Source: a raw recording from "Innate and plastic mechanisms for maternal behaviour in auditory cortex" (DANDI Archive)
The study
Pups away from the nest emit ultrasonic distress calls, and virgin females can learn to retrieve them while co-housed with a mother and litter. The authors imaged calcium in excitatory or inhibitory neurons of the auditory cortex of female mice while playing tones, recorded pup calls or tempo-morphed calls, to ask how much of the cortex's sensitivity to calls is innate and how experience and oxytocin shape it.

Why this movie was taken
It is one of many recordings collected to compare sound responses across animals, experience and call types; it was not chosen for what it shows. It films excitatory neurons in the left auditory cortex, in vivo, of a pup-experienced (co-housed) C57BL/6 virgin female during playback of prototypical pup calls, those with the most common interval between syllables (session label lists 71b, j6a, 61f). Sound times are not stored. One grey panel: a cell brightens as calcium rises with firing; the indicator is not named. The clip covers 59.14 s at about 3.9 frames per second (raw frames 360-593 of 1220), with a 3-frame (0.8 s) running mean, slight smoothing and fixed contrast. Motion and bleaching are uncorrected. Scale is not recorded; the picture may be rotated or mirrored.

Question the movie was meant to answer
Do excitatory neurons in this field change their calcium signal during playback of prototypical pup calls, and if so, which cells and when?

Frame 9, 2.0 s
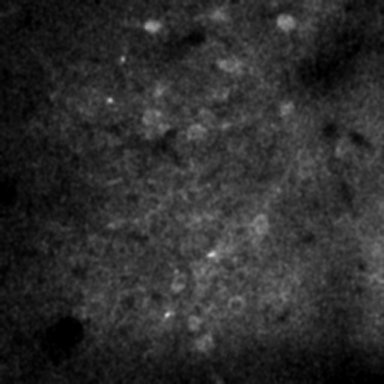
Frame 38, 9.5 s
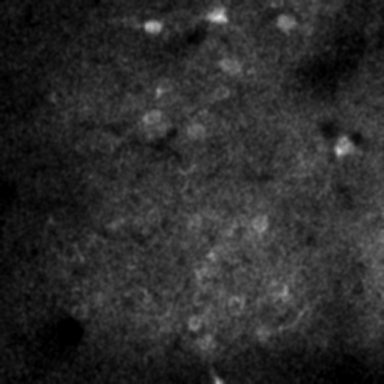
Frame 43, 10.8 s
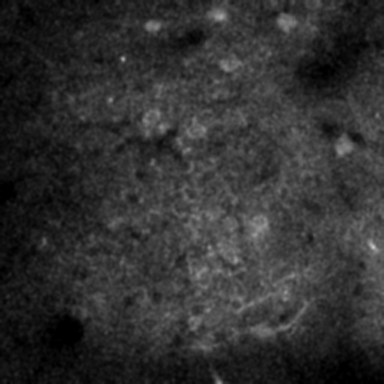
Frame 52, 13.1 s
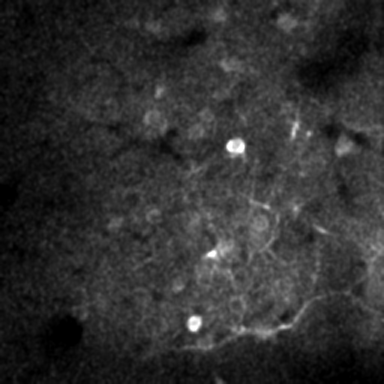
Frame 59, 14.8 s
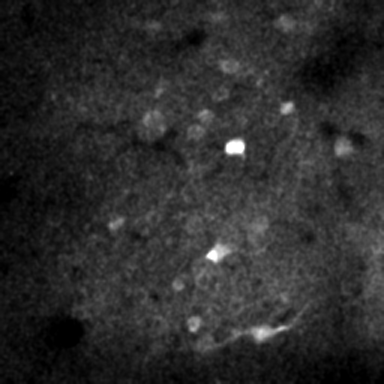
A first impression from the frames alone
One point-like site flashes four times, mostly without the soma it seems to belong to. Seen: a compact punctum appears at nearly the same place at 1.5-2.0, 26.9, 37.1 and 50.7 s. A straight process aligned with the bottom-edge cell lights through this site at 52.2 s, yet that soma is not clearly visible at 1.5-2.0 or 26.9 s. Inference: this could be a dendritic hot spot with local calcium entry independent of somatic spikes, or a bouton of another cell crossing there. The notes mention only the flash near 50 s.

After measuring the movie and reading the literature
Flashing dot is probably a passing neighbour's fibre
A tiny spot near a nerve cell in mouse auditory cortex flashes at one fixed place in two recordings, but it mostly ignores that cell's activity and often shows a thin fibre running in another direction, so it is more likely a swelling on another cell's passing fibre than a hot spot on that cell's own branch, although no depth data exist to prove it.

Is the point that flashes beside a pyramidal-looking cell a private hot spot on that cell's dendrite, or something passing by? The decisive test, tracing it in depth or filling the cell, cannot be run: there is one plane. What follows about ownership is inference.

Seen: the flashes are real. After registration one site brightens four times, centroids within 1 px. It flashes four more times in a second recording of the same field and mouse. So eight of eight clear flashes share one place, which drift or noise would not give. The 3-frame running mean blurs onsets by about a frame, so the punctum's 1-2 frame lead in the third flash means nothing. Projection matters more: in a maximum projection the soma's process, the point and the straight segment look like one line, though they light at different times. Overlap of structures at different depths could by itself have produced the apparent ownership.

The claim 'mostly without the soma' must be narrowed. The soma is silent in two of four flashes, starts with the third in a wider burst, and is already active in the fourth. The reverse test is more informative: eight of nine soma peaks leave the point dark, and flashes fall near soma peaks no more than chance, while the cell's proximal process follows the soma at r=0.93.

A thin tail at 5-25 degrees is present in five of eight flashes, a direction unlike the soma's process (68-74 degrees). Three flashes show no significant tail, and one shows signal towards the soma, during a burst. The straight segment at 52 s is dark in all four flashes. The second recording opens with soma and point both raised, which could be a joint event.

On balance, a varicosity or short piece of another neuron's fibre is favoured (about 0.75), an axonal bouton specifically about 0.5. A dendritic spot or spine of the bottom cell remains possible. The cause of the flashes, including any link to pup calls, is untested because sound times are not stored. The claim covers this one site in one mouse.

The nearest paper opened, PMC6821494, already warns that crossing axons and boutons would look like strongly independent dendritic or spine activity, and excludes them. Nothing new in principle is left here. The dataset record mentions no subcellular signals; the source paper could not be opened.

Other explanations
1. Local calcium hot spot on the bottom cell's dendrite, independent of its spikes (about 0.10). For: lateral alignment; 2 of 4 flashes with a silent soma. Against: 8 of 9 soma peaks leave it dark, although a connected proximal dendrite should fill by back-propagation (established knowledge, inferred to apply here); the tail direction.
2. A spine of the bottom cell (about 0.08). For: single spines can be active alone (about 30% independent activity in PMC6821494). Against: tail in 5 of 8 flashes; no back-propagated signal.
3. Dendrite or spine of another cell (about 0.25, inside the 0.75 for another cell's neurite). Not separable from a bouton here.
4. Artefact (about 0.03): against, fixed site after registration, rise and decay over several frames, soma and neighbour unchanged in flashes 1 and 2, no duplicated frames (minimum frame difference 3.8), repeats in another recording.
5. Every flash has a somatic transient hidden by focus (about 0.04): against, the soma fires visibly in the same plane later; not excluded for slow focus drift, since it is faint before 37 s.

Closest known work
PMC6821494 (opened, passages), the nearest: soma, dendrites and spines imaged together in motor cortex. Same: crossing axons and boutons 'would otherwise appear as strongly independent dendrite or spine activity', and bead-on-a-string boutons beside dendrites were excluded; independent activity was rare in L2/3 dendrites and near 30% in spines. Differs: motor cortex, traced dendrites, 3D sampling. Left as new: only this one site in auditory cortex, no new principle.
PMC6664352 (opened, passages): review; boutons show calcium transients reflecting the parent axon's spikes. General.
PMC6974354 (abstract only): strong soma-dendrite coupling in V1 layer 5; supports expecting a trunk site to follow the soma. Different area and layer.
PMC5928246 (abstract opening only): auditory cortex imaging protocol down to single spines; no comparison made.

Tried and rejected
A field-wide search for compact sites missed the punctum itself, so its counts and zeros are not evidence. A search for a distant partner of the punctum found nothing convincing (best r 0.42 and 0.36). Trunk extrapolation gave inconsistent offsets, so lateral misalignment is not used. My first draft said the tail was general; the per-event test narrowed this to 5 of 8. It also gave 0.8 and 0.65 for another cell and axon; both were lowered.

